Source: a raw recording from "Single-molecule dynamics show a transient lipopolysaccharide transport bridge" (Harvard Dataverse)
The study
The authors follow single dye-labelled subunits of the machine (LptA, B, C, D or E), which carries LPS from the inner to the outer membrane, in bacteria inferred to be live Escherichia coli.

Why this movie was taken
It is one of several recordings comparing labelled LptA with and without arabinose induction of extra wild-type LptC. This is an uninduced control. Yellow to white is LptA, a periplasmic subunit (tag and dye unknown). Blue is cell bodies from one inverted phase-contrast still taken about 15 s earlier and repeated in every frame, so it cannot show change and may be offset. TIRF lights only the cell side next to the coverslip. 150 frames, 0.10 s apart, 0 to 15.2 s of a 51 s recording; no stimulus is recorded. The 30.7 µm square is a spot-rich crop (0.080 µm per pixel), smoothed, background-subtracted, at fixed contrast, without bleach or drift correction. Spots can vanish by bleaching, blinking or leaving the lit zone; some may be dye on the glass. Brightness and spot counts cannot be compared between movies.

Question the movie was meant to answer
How do single LptA molecules behave in cells without induced extra LptC, as a baseline for induced cells?

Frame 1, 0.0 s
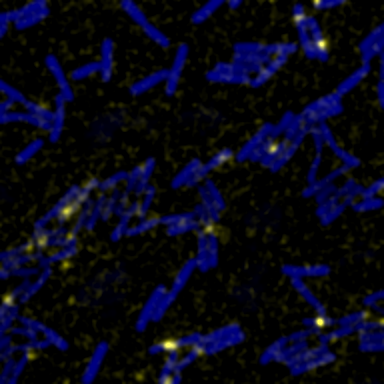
These rod-shaped bacteria, probably live E. coli, must keep moving newly made LPS to their outer membrane, where it forms the outer-leaflet barrier. From other work, the ATPase LptB, with LptF and LptG, drives LPS out of the inner membrane and onto LptC. LPS then passes along periplasmic LptA to LptD and LptE, which insert it at the cell surface. LptA's folded domains join end to end with those of LptC and LptD, forming a bridge across the periplasm. An LptA held in a bridge should barely move, whereas an unbound one should diffuse far enough in 0.1 s to blur into haze.

The recording tests how long LptA stays put at normal LptC levels, the baseline for asking how additional LptC docking sites alter that behaviour.

At the start, a minority of cells carry compact LptA spots, along their sides, near their ends or where neighbours touch, while many show none. The compact spots are candidates for bridge-bound LptA, though the brightest may hold several molecules. Fainter, elongated signal along some clustered cells could be mobile LptA or out-of-focus dye. A few spots lie off the cells and may be dye on glass. One frame cannot establish binding; persistence will.

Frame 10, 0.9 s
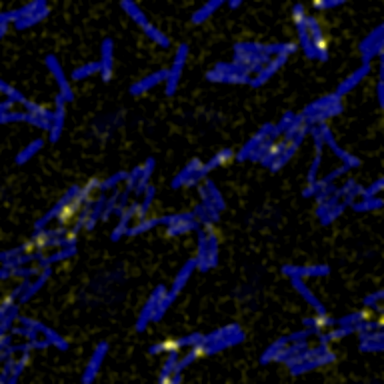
Several LptA spots pass the first persistence test: they appear held in place for 0.9 s, long enough for a freely diffusing periplasmic protein to cross much of a cell. The spots in the paired cells near the top, inside the upper-right-of-centre cluster and on the rod near the bottom edge all remain at their sites, as expected if LptA is docked in a bridge. Dye stuck beneath a cell would look the same, so immobility alone does not prove docking.

The bottom spot stays very bright and is often two-lobed, so it probably contains more than one LptA. The spot where cells meet at lower right starts to dim and flicker at 0.6 s without moving, perhaps because one of several dyes bleached or blinked.

On a rod at lower left, LptA behaves differently. Weak, shifting signal becomes a compact spot at 0.6–0.7 s, which then shifts about 0.6 µm along the rod's edge by 0.9 s. This looks like a mobile LptA, although it is too early to say whether it has docked. Elsewhere, signal at the central cell junction comes and goes, and the haze along the left-hand cluster keeps changing shape, which mobile LptA, blinking or noise could all produce. No release from a bridge can yet be identified.

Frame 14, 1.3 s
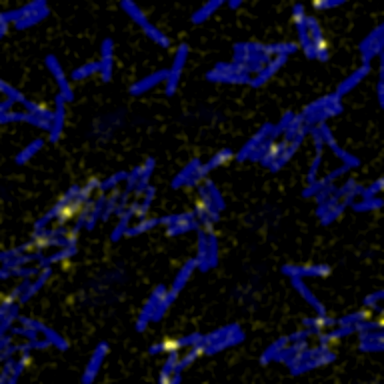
A spot of LptA at the central cell junction becomes visible by 1.0 s, having been absent at 0.9 s, and then stays at the same edge of the cell pair through 1.3 s, dimming briefly at 1.1 s. A diffusing LptA captured by a bridge could look like this. However, no mobile spot is seen arriving, and signal already came and went around this junction, so an already immobile dye recovering from a dark state is at least as likely.

A fainter spot that strengthens just outside the left-hand cluster, apparently off any cell, cautions that dye on glass may also switch on without any binding.

The LptA spot inside the upper-right-of-centre cluster fades at 1.0–1.1 s and returns at the same site, which fits blinking better than release and rebinding. The paired cells near the top, the left-hand cluster and the bottom rod keep their main spots in place, extending the apparent dwell to 1.3 s. In the left-hand cluster, neighbouring weaker spots fade without visibly moving, so bleaching and release remain indistinguishable.

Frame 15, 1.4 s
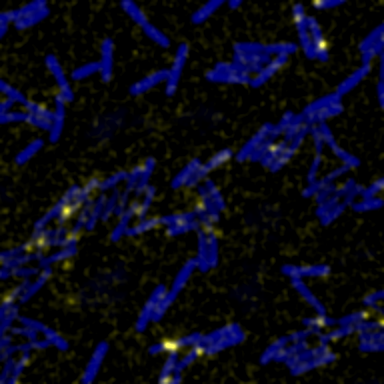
No LptA visibly changes site over this 0.1 s step, so the held population simply gains one more frame of dwell. The paired cells near the top, the left-hand cluster and the bottom rod all keep their main spots in place, as expected if those LptA molecules are docked, though stuck dye would do the same.

LptA at the central cell junction dims at its site without spreading into haze. One frame of dimming is within the flicker already seen there, so it is not evidence of release, and it adds a little to the case for a blinking, already immobile dye over fresh capture. The spot on the cell beside the bottom rod brightens slightly in place, again no more than flicker.

The two faint signals lying off the cells beside the left-hand cluster also persist, a reminder that dye on glass can match a bridge-bound LptA in staying still.

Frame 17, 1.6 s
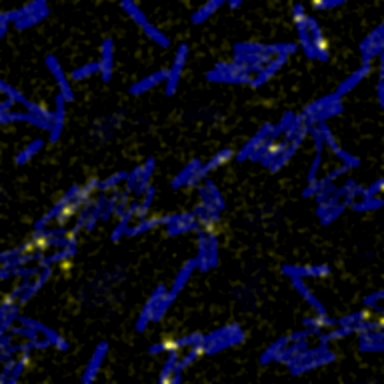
LptA at the upper edge of the central cell junction ends a visible stay of about half a second: its spot is still at the same site at 1.5 s and is lost in haze at 1.6 s. A bridge could have released it, but no departing molecule is seen, and blinking or bleaching would look identical. The signal slightly farther along the junction at 1.6 s was already there at 1.4 s, so it does not show a hop.

LptA near the end of the rod above this junction changes from a smear to a more compact spot at 1.6 s. A mobile molecule pausing at a docking site could do this, but one frame is too little to call it capture.

The main spots in the paired cells, left-hand cluster and bottom rod stay put, extending their dwell to 1.6 s. Of the two off-cell signals, one brightens in place while the other fades, showing that dye probably stuck to glass can mimic both a long dwell and a sudden loss.

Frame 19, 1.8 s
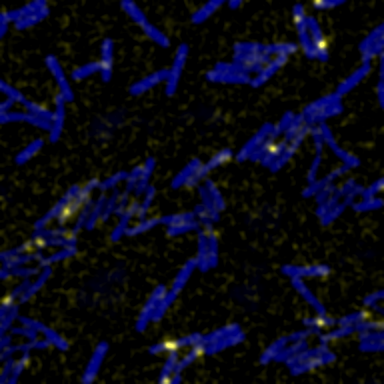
LptA near the end of the rod above the central junction does not stay docked. Its brief compact spot weakens at 1.7 s and is an elongated smear again by 1.8 s, which favours a molecule still moving within that cell, or flicker, over the capture suggested earlier.

At the central junction, LptA sharpens into a bright spot at 1.7 s where there was haze at 1.6 s, then almost disappears at 1.8 s. A molecule pausing for a single frame could do this, but so could blinking, and no arrival or departure is visible.

The brighter off-cell signal dims at 1.7 s and is gone by 1.8 s without moving. Dye probably stuck to glass can therefore end a dwell with no bridge involved, so the in-place fading of a cell-associated spot beside the left-hand cluster cannot be called release.

LptA in the paired cells, left-hand cluster and bottom rod still holds its main sites, extending those dwells to 1.8 s.

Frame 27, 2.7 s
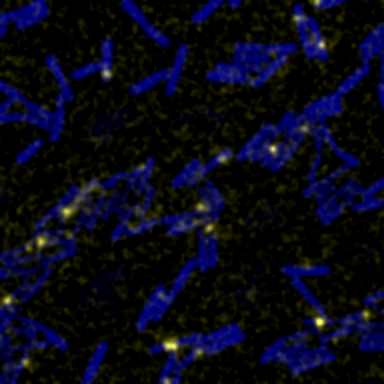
LptA in the T-shaped cell pair at upper left gives the clearest movement so far, and it comes in stages. Haze where the two cells meet sharpens into a spot at 1.9 s that creeps about 0.3 µm by 2.2 s, shifts another 0.4 µm toward one rod end within a single frame, and then stays there from 2.3 to 2.7 s. A freely diffusing LptA should not stay compact for so long, so this molecule may be tethered to a mobile inner-membrane complex through LptC and then have stopped, or be pausing briefly at successive sites. Two dyes blinking in turn could look similar.

LptA at the upper edge of the central junction reappears by 2.5 s near its earlier site, favouring blinking or repeated occupancy over permanent loss.

In the paired cells, one spot dims abruptly at 1.9 s by about a third and stays dim in place, as if one of several dyes went dark. The lower-right junction spot recovers fully by 2.4 s, so its earlier dimming was probably blinking rather than bleaching.

The left-hand cluster and bottom rod keep their main LptA spots, extending those dwells to 2.7 s.

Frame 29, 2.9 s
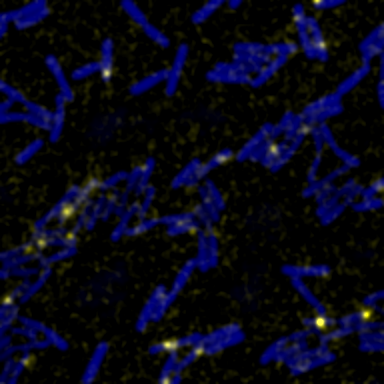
LptA at the central junction loses both of its compact spots within 0.2 s. The upper-edge spot falls to haze at 2.8 s, while the one below it weakens and broadens before fading by 2.9 s. That broadening could be a molecule loosening from its site, but it lasts one frame in dim signal. The upper site has already gone dark and returned, so blinking or repeated brief occupancy still fits better than permanent release. A faint spot beneath the adjoining cell pair at 2.9 s cannot be linked to either loss.

LptA in the T-shaped pair stays near the rod end after its shift, so its movement has paused there, as docking would predict.

In the bottom rod, one lobe dims at 2.9 s while the other holds, supporting more than one dye at that site. LptA on the cells to the right of the lower-right junction brightens sharply in place at 2.7–2.8 s, while the junction spot itself simply stays bright. With no arriving molecule visible, dye recovery or added LptA could explain the gain.

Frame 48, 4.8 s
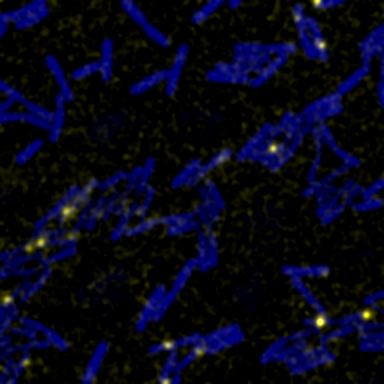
LptA in the T-shaped cell pair ends its stay near the rod end by moving. Its spot dims at 3.0–3.1 s, shifts sideways by about a quarter of a micrometre at 3.2 s, and lies about a third of a micrometre back toward the junction by 3.5–3.7 s, where it is again nearly as bright as during its hold, before vanishing at 3.8 s. A loosely held molecule that came free, paused again and then left or bleached would do this. Its final loss is abrupt, so it does not show which.

In the bottom rod, the lobe that dimmed at 2.9 s recovers, so that loss was reversible. By 4.5 s only the lobe nearer the rod's end remains, and it has dimmed by 4.8 s. These separate losses support several dyes sharing the site, either on clustered LptA or on stuck material.

On the lower-left rod, LptA that was moving before 0.9 s is still fixed where it stopped, an apparent hold of 3.9 s. Movement followed by a stop is harder for a dye already stuck to glass to mimic.

At the central junction, LptA is compact at 3.5 and 4.3 s but not in between, again suggesting blinking or brief occupancy. LptA in the top paired cells, left-hand cluster and upper-right-of-centre cluster keeps its main sites, extending the apparent dwell to 4.8 s despite flicker.

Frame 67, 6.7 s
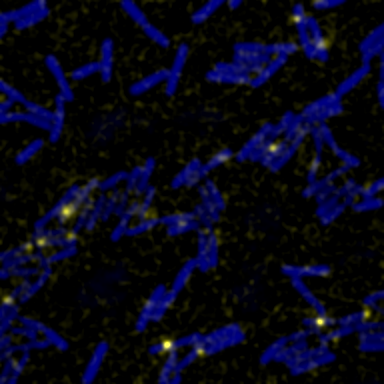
LptA ends several holds in this interval. On the lower-left rod, the spot that stopped moving at 0.9 s keeps its site through 4.9 s and is lost at 5.0 s. Weak, shifting signal then appears along the same rod, brightening for one frame at 5.6 s about two thirds of a micrometre away. A molecule that docked for about 4 s and was released would look like this, although a second LptA in that cell cannot be excluded.

In the cell below the bottom rod, LptA held at the edge of the view since the start starts to shift at 5.7 s and has left its site by 6.0 s. A spot further along that cell at 6.5 s is smeared and displaced again at 6.6 s, so this cell contains mobile LptA.

The bottom rod's site becomes two-lobed at 5.8–6.1 s, but the new lobe lies on the side nearer the rod's end, opposite the one lost at 4.5 s. It is therefore not the old dye recovering, and a brief visit by another LptA, or another blinking dye, fits better.

The spot to the right of the lower-right junction dims from 6.0 s without moving, as one of several dyes going dark would do. LptA keeps its main sites in the left-hand cluster, including a weaker neighbour at its lower edge, and in the upper-right-of-centre cluster, so these apparent dwells reach 6.7 s.

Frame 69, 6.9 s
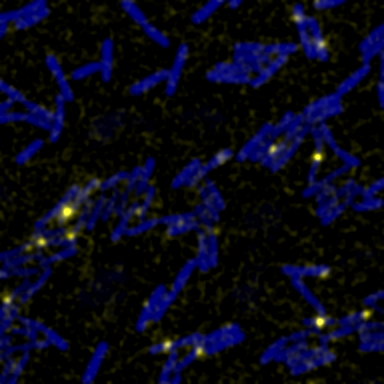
LptA in the slender cell just below the right-hand cluster gives the most capture-like sequence so far, with an approach visible. Signal near the far end of that cell at 6.6 s becomes an elongated streak about 0.9 µm further along at 6.7 s, a weak compact spot another 0.4 µm on at 6.8 s, and one of the brightest spots, 0.3 µm beyond that, at 6.9 s. The steps shorten as the spot sharpens, as expected of a mobile LptA that slows and docks, because its light stops being smeared along its path. Several dyes blinking in turn along the cell could imitate this, but would have to do so in order. Movement closer to the coverslip could add to the brightening. Capture still needs the spot to stay.

LptA to the right of the lower-right junction brightens again from 6.8 s, so its earlier dimming was not clearly the loss of a dye, and blinking fits better. The bottom rod's spot dims at 6.8 s and remains weaker in place. In the top paired cells, the lower spot tightens again by 6.9 s, arguing against release. The left-hand cluster keeps its main sites.

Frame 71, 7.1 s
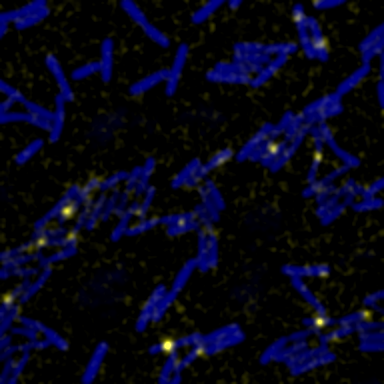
LptA in the slender cell below the right-hand cluster passes the first test of capture, staying at the same site through 7.1 s, about 0.3 s after its compact spot appeared. Free LptA should have moved away or blurred in that time, so docking remains plausible. The spot dims by 7.1 s without shifting, however, which a blinking, already immobile dye would also do.

The bottom rod's LptA site brightens sharply at 7.0 s and stays bright at 7.1 s, reversing its recent dimming. No molecule is seen arriving, so dye recovery at a site holding several dyes fits better than fresh recruitment. The spot on the cell beside it weakens at 7.0 s without visibly moving toward it.

At the central junction, haze condenses into a small LptA spot at 7.1 s, so far for only one frame. LptA in the left-hand cluster and the upper-right-of-centre cluster keeps its main sites despite flicker, extending those dwells to 7.1 s.

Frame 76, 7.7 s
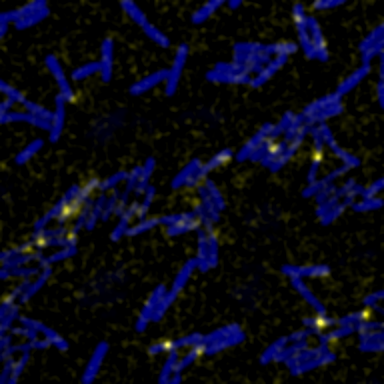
LptA in the slender cell below the right-hand cluster now looks more firmly held: its spot stays at the same site through 7.7 s, about 0.9 s after appearing, and recovers from its dimming. This strengthens the case for capture by a bridge, although an immobile dye that switched on would behave the same way.

LptA at the central junction does the opposite. Its compact spot spreads into haze by 7.2 s and is a streak along the cell at 7.7 s, suggesting a brief pause or chance brightening in a mobile pool, not stable docking.

A new spot emerges at 7.4 s beside the end-to-end cell contact at far upper left and persists. It sits slightly outside the cell outline, so docking, dye on glass and offset of the still image all remain possible.

The bottom rod's surge collapses at 7.2 s without moving, favouring blinking over recruitment. The left-hand cluster's main LptA spot blurs at 7.3 s but recovers at its site, alongside changing haze.

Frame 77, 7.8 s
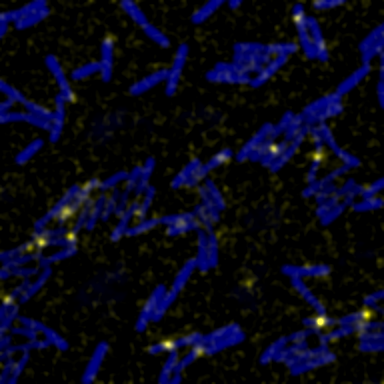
LptA in the slender cell below the right-hand cluster dims but holds its site, taking its dwell to about 1.0 s. This still fits capture by a bridge, or a stuck dye that switched on.

LptA at the central junction contracts from a streak into a rounder patch at 7.8 s. Similar condensations there have dissolved within a frame or so, so a mobile pool or a flickering one explains this better than new docking.

A faint spot appears at a rod tip in the upper-left T-shaped pair, where LptA had been absent. It could be a newly visible or returning molecule, but no arrival is seen. A comparable spot switches on in open space away from any cell, showing that such one-frame appearances need no bridge.

The left-hand cluster, upper-right-of-centre cluster and lower-right junction keep their main LptA sites.

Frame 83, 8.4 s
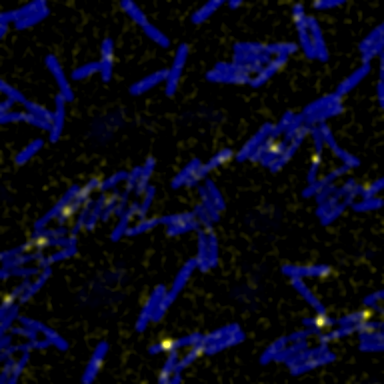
LptA on the bottom rod makes another visible approach. A second spot appears near the rod's end at 8.0 s, about 1.2 µm from the held spot, lies only about half a micrometre away at 8.1 s, and by 8.3–8.4 s the two are one compact, bright spot. A mobile LptA that slowed and joined an occupied site, perhaps docking beside it, would do this. A brief extra lobe on the same side at 5.8–6.1 s means that neighbouring dyes blinking in turn remain possible. Recruitment needs the added brightness to last.

LptA in the slender cell, held at one point for about 1.4 s after its approach, steps about 0.2 µm between 8.3 and 8.4 s and becomes dimmer, while held spots in other cells do not shift. The molecule may have hopped to a neighbouring site, or one of two close dyes may have gone dark and left the other, so this need not be one continuous dwell.

Other LptA stays end without visible movement. The spot at the left-hand cluster's lower right edge is gone by 8.3 s, the one beside the far upper-left contact vanishes at 8.0 s after about half a second, and the lower spot in the top paired cells is lost by 8.3 s. Release, bleaching and blinking all remain possible.

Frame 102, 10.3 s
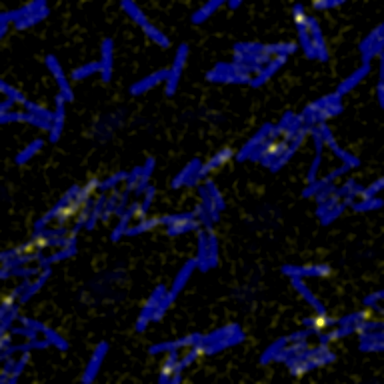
LptA takes up a new hold in the cell below the bottom rod, again after visible movement. Signal near the edge of the view at 8.3 s shifts along that cell from 8.4 to 8.6 s and condenses at 8.7 s into a spot that stays put through 10.3 s. Arrival within that cell fits docking, and the bottom rod's own spot is still bright at the time, so no transfer between cells is implied.

The bottom rod's added brightness fades by 8.7 s, so the approach at 8.0–8.4 s is better read as brief occupancy or blinking than lasting recruitment. Its original spot then flickers, brightening again at 9.1–9.2 s, and ends between 9.6 and 9.7 s.

LptA in the slender cell holds its second position through 9.4 s and is gone at 9.5 s, for a total stay of about 2.6 s. A spot appears for about 0.2 s at 9.7–9.8 s, nearly half a micrometre away in the same cell. It could be the released molecule passing through, or another LptA, so bleaching is no longer the only simple reading.

In the T-shaped pair, LptA appears for about 0.3 s at 9.5–9.7 s near a rod tip, and a spot at the lower edge of the lower-right cluster comes and goes from 9.9 s. The lower-right junction, upper-right-of-centre cluster and left-hand cluster keep their main sites. Short and long stays therefore coexist, as expected for mixed binding lifetimes, but also for uneven dye survival.

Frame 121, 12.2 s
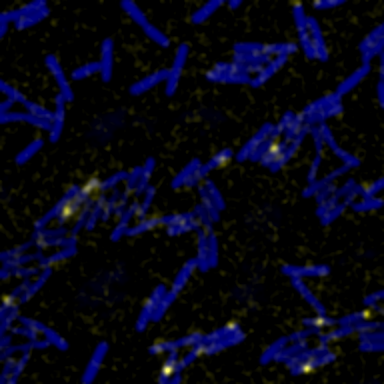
LptA at the right edge of the upper-right-of-centre cluster makes a short stay with movement visible before and after it. Haze from 10.7 s gives a bright spot for one frame at 11.0 s, spreads back into haze at 11.1–11.4 s, and sharpens about 0.7 µm away into a very bright spot that holds from 11.6 to 12.0 s. At 12.1 s it has broadened, dimmed and shifted about 0.3 µm, and by 12.2 s only haze is left. A mobile LptA docking for about half a second and then leaving fits this better than bleaching in place, although several blinking dyes remain possible. The cluster's older spot holds throughout, so neighbouring sites end independently.

Long-held LptA is also lost. The top paired cells' remaining spot vanishes in one step by 10.6 s, without movement, so release and bleaching both fit. On the cells below the left-hand cluster, one held spot is gone by 10.8 s and another fades at 11.3–11.5 s. A shifting spot appears in these cells at 11.0–11.2 s, up to about 1 µm from the first loss. It could be the departing LptA, but a gap of about 0.2 s leaves that unproven.

The lower-right junction site dims sharply from 12.1 s. LptA at the lower-right cluster's lower edge moves and alternates between compact and diffuse, suggesting repeated brief occupancy. The left-hand cluster keeps its main spot.

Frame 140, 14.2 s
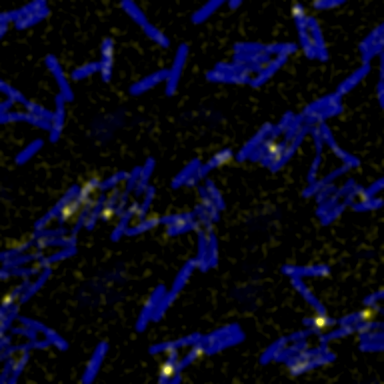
LptA in the cell below the bottom rod, held since 8.7 s, brightens sharply at 12.2–12.3 s and stays at the higher level through 14.2 s, with no shift of its site. A second LptA joining the first would do this, perhaps in the same bridge or one beside it. A dark dye already there recovering for good would look the same, and no approach is visible.

LptA in the slender cells between the left-hand cluster and the central junction shows a new hold. Diffuse signal at 12.6 s becomes a compact spot in the next frame and stays put through 14.2 s, about 1.4 s. Docking onto a bridge fits, but a stuck dye switching on also fits.

LptA along the lower edge of the lower-right cluster appears loosely held. Its spot shifts stepwise from 12.4 s, blurs at 12.8–13.4 s, then sits about 1 µm from its earlier position from 13.5 to 14.1 s before spreading into haze. This suggests a mobile LptA pausing at successive sites, though separate dyes blinking could mimic it. LptA in the T-shaped pair likewise shows brief spots at 13.6 and 14.0–14.1 s, then a streak along one rod. In the top paired cells, a new spot settles by 13.9 s about 0.6 µm from the site lost at 10.6 s.

The lower-right junction recovers, so its dimming was not a lasting loss. The left-hand and upper-right-of-centre clusters keep their main LptA sites to 14.2 s.

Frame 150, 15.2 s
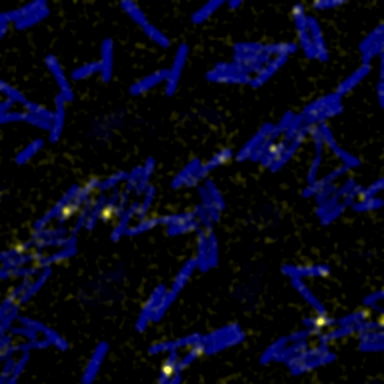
LptA at the far-left edge of the view, held since the start, disappears within one frame between 14.5 and 14.6 s after a stay of 14.5 s. Nothing moves away, so a single bleaching event and a fast release remain indistinguishable. LptA just right of the lower-right junction loses much of its signal between 14.5 and 14.6 s, in place, but this spot has recovered before. A bright spot about 1.5 µm away at 15.1–15.2 s appears too late, with no visible path, to be the departed molecule.

More mobile-looking LptA also disappears: the streak in the T-shaped pair and the lower-right cluster's haze are gone by 14.4 s. On the cells at far left, haze forms a compact spot that flickers and shifts, so capture is unproven.

LptA in the slender cells beside the left-hand cluster extends its hold to about 2.4 s, and the brightened spot below the bottom rod also stays. The left-hand cluster and upper-right-of-centre cluster keep sites seen since the start, shifting by no more than about 10 nm on average over 15.2 s, which is far stiller than LptA tethered only to a fluid membrane should be. A bridge held at both membranes would do this, as would stuck dye. With normal LptC, then, the baseline mixes mobile LptA, transient stays and long stays, as dynamic bridges would, but bleaching, blinking and stuck dye prevent reading these as bridge lifetimes.

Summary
LptA is a periplasmic subunit that links LptC, on the ATP-driven inner-membrane complex, to LptD at the outer membrane. Together they form a bridge that carries LPS to the cell surface. A bridged LptA should stay put, whereas a free one should blur within a 0.1 s frame. Here, compact LptA spots kept the same sites in the left-hand and upper-right-of-centre clusters from 0.0 to 15.2 s, shifting by no more than about 10 nm on average. The lower-right junction site persisted too, dimming and recovering. Other stays were shorter, and several began or ended with visible movement. LptA on the lower-left rod moved until 0.9 s, held to 4.9 s and was followed by shifting signal. LptA in the slender cell travelled about 1.5 µm between 6.6 and 6.9 s, stopped, stepped 0.2 µm at 8.4 s and was gone at 9.5 s. LptA at the edge of the upper-right-of-centre cluster held from 11.6 to 12.0 s, then broadened and shifted as it was lost. LptA below the bottom rod arrived by 8.7 s and brightened in place at 12.2–12.3 s. Other spots vanished without moving, including the far-left one after 14.5 s.

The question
The movie answers partly. At uninduced LptC levels, LptA signal is a mixture: stationary spots lasting at least 15.2 s, stays of half a second to several seconds (0.9–4.9, 6.9–9.4 and 11.6–12.0 s), and mobile spots or haze. Movement followed by a stop is seen several times (0.9, 6.9 and 8.7 s), and possible departures at 5.0, 9.5–9.8 and 12.1 s. This is the pattern dynamic bridges would give. The movie does not establish bridge lifetimes, because bleaching, blinking and stuck dye can mimic release or docking, the longest stays are cut off by the clip, and several spots probably hold more than one dye. It also cannot tell a full bridge from LptA docked on only one partner, or show any effect of extra LptC, which needs tracks pooled from many control and induced cells.

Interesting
1. LptA signal recurs or builds up at some sites. The upper edge of the central junction lit up at 1.0–1.5, 2.5–2.7 and 5.7–6.0 s within about 0.2 µm, and the site below the bottom rod brightened lastingly at 12.2–12.3 s without shifting. Docking platforms could be reused, or one bridge could hold two LptA molecules, but blinking dyes would look the same. Confidence is low. Two-colour LptA and LptD imaging, with dye-blinking controls, would test it.

2. Some LptA moves while staying compact, as in the T-shaped pair (1.9–3.7 s), which crept, jumped 0.4 µm, paused and moved back. It may ride an LptC-containing inner-membrane complex not anchored to LptD, since LptA binds LptC directly and more tightly than it binds itself [PMC5575297]. Confidence is low to moderate, because the spots are few and dim. Co-tracking LptA with LptB, and repeating with LptA unable to bind LptC, would help.

3. Spots are uneven: several rods show no clear spot, while others keep one near an end or cell contact. Bridge numbers could differ between cells, but sparse labelling, TIRF depth and the old cell image could explain this. The pattern is moderately clear, its cause uncertain. Measuring labelled LptA per cell, with fresh outlines and unlabelled-strain dye controls, would test it.

